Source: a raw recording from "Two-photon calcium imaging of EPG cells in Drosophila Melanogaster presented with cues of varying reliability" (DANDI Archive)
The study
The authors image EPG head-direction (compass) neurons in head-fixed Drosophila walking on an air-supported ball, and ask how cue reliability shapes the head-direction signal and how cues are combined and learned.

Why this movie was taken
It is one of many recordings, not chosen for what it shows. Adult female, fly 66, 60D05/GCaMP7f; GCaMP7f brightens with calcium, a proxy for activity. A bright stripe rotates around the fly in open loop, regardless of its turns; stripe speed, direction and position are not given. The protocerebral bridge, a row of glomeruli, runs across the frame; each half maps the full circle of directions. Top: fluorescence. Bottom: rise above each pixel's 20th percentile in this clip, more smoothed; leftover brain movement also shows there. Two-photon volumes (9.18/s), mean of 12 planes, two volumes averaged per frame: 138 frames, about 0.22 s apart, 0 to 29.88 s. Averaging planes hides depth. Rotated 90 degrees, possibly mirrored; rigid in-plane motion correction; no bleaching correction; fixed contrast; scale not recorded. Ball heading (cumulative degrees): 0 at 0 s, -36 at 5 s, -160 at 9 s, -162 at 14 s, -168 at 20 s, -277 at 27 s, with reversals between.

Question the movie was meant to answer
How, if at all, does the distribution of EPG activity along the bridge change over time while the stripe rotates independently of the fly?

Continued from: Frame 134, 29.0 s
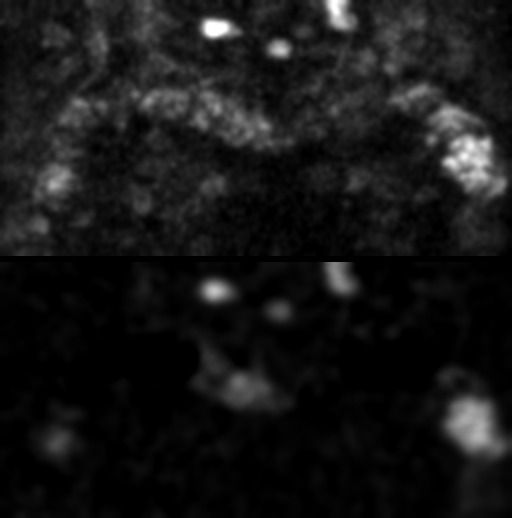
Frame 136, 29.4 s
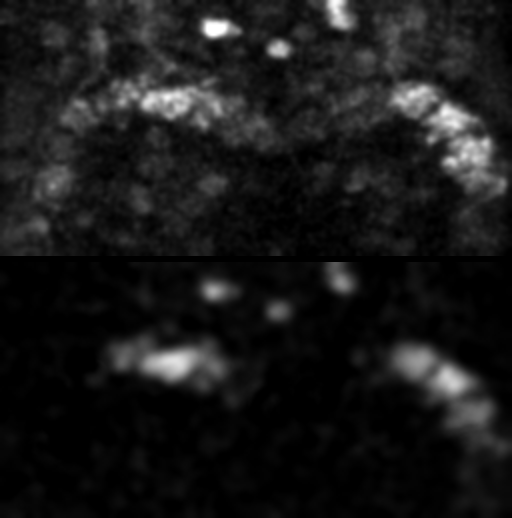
The EPG bump swings back from the seam to mid-map and regains full strength, so the compass can still reach its earlier heading. The move starts gently. By 29.2 s the opposite outer end has gone quiet, while calcium creeps toward the midline from the leading outer end and outward from the near-midline copy in the other half. It then speeds up: by 29.4 s strong peaks stand mid-row in both halves, one to two glomeruli on, and the near-midline copy has almost gone. Early activity in the glomeruli ahead favours a fast slide over a jump. The dimmer outer glomerulus still trailing could be GCaMP decay or the edge of a broad bump.

The full-size swing returns after several small ones near the seam, so those smaller swings did not mark a lasting shift of heading. The move is of the same kind as the earlier stripe-like rhythm, but no ball reading covers these seconds, so a turn acting through PEN neurons cannot be excluded.

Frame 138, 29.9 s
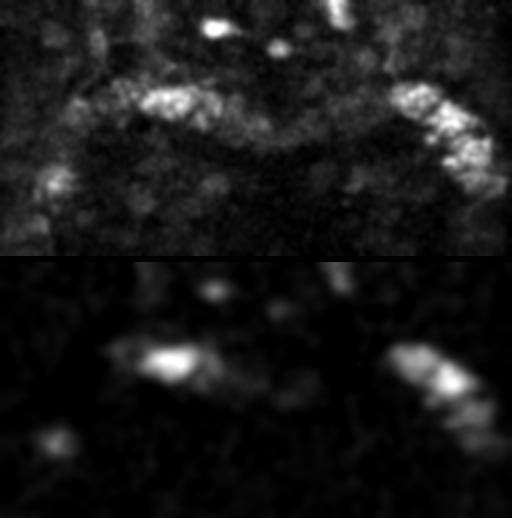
The EPG bump overshoots slightly, then starts to reverse within mid-map. By 29.7 s both peaks are stronger and lean about half a glomerulus further on, toward the midline in one half and outward in the other, while the trailing outer glomerulus nearly goes quiet. By 29.9 s the balance tips back: that glomerulus rises again and the leading shoulders dim in both halves. Its quick fade and recovery indicate changing activity at the bump's edge rather than simple GCaMP decay.

At 29.9 s the opposite outer end also rises, with a faint rise just across the midline. This matched pair could mark a weak competing heading near the seam, poorly suppressed by inhibition, but it appears only in the last frame.

Over the clip, the bump mostly swings between mid-map and the seam, with a probable lap at about 4.1 to 5.2 s and most of another between 6.5 and 10.3 s. The roughly 2 s rhythm continued while the ball was still, so a passing stripe that repeatedly tugs the bump without capturing it explains the reversals better than alternating turns through PEN neurons. Turns may have added to some of the larger moves. Without stripe position and fine ball heading, the cause remains unresolved.

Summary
EPG neurons hold one heading estimate as a bump of activity on the ellipsoid body ring, and their axons repeat it in each half of the bridge. From other work, recurrent excitation and broad inhibition keep the bump compact, PEN neurons shift it during turns (PMC5440168), and ring neurons tie it to visual cues.

Here the bump starts near the seam where the circular map is cut open and swings to and fro, with a probable full lap from about 4.1 to 5.2 s. It crosses the seam again (8.1 to 8.5 s), goes most of the way round by 10.3 s, slips back and stays near one heading until 15.7 s while still rocking. A fast move brings it to mid-map by 16.1 s, and it is back at the seam by 17.2 s, by an uncertain route. From 18.1 s it mostly alternates between mid-map and the seam side, roughly every 2 s but every 1 s around 26 to 28 s, ending mid-map at 29.9 s. A stripe that passes regularly and tugs the bump through ring neurons is the preferred guess for the rhythm, with turns acting through PEN neurons adding to some larger moves.

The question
The movie answers partly. EPG activity clearly changes position: outer and near-midline glomeruli lead at 0.0 and 23.1 s, mid-row glomeruli at 6.3, 16.1 and 29.9 s. The two halves report almost the same heading in every frame, so one heading signal is moving, mostly by reversals. Bump strength and width also vary.

Whether the bump follows the stripe is not settled. It is not locked to a steadily turning stripe, because it reverses. But its position varies with a period of about 1.9 s, including 11 to 14 s, when the ball stays within 4 degrees. Another recording of this fly and recordings of two other flies, one of which scarcely turned, show the same period; a fourth fly cycles three times more slowly, as a slower stripe would give. This points to the stripe as pacemaker, though its path is not given. Self-motion is less clear. In the seconds with at least 30 degrees of ball turning, the bump nearly always moved in the direction opposite in sign to the ball reading, but this did not hold in the other recording of this fly. Aligning both traces with bump position would decide.

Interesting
1. The bump often loosens before relocating (4.4, 5.7, 16.8, 17.9, 22.7 s): activity becomes weak and widespread. Inhibition may briefly fail to select one heading. Confidence is moderate, because GCaMP kinetics and frame averaging also blur fast slides. Faster imaging, and silencing inhibitory Delta7 neurons, would test it.

2. Bump strength varies with heading and perhaps with turning. Relative to baseline, the bump is weakest on one side of the seam and about equally strong mid-map and just across the seam. The strongest moments, 8.5 to 8.9 s and 23.8 to 24.2 s, fall in the seconds of largest ball change (73 and 57 degrees), in line with other work (PMC5440168, PMC9729112). Confidence is low, because the bump is also strong around 13 s with a still ball. Comparing bump strength with stripe position and turning speed, including in darkness, would test it.

3. The two copies look unequal at the seam side: the near-midline copy is dimmer than the outer one (23.1 s), whereas mid-map copies nearly match. Relative to each site's own baseline the seam-side copies rise about equally, by some 60 percent, so uneven expression or depth, rather than unequal output, probably explains the difference. Confidence is fairly high. Imaging single planes with a calcium-insensitive second fluorophore would confirm it.

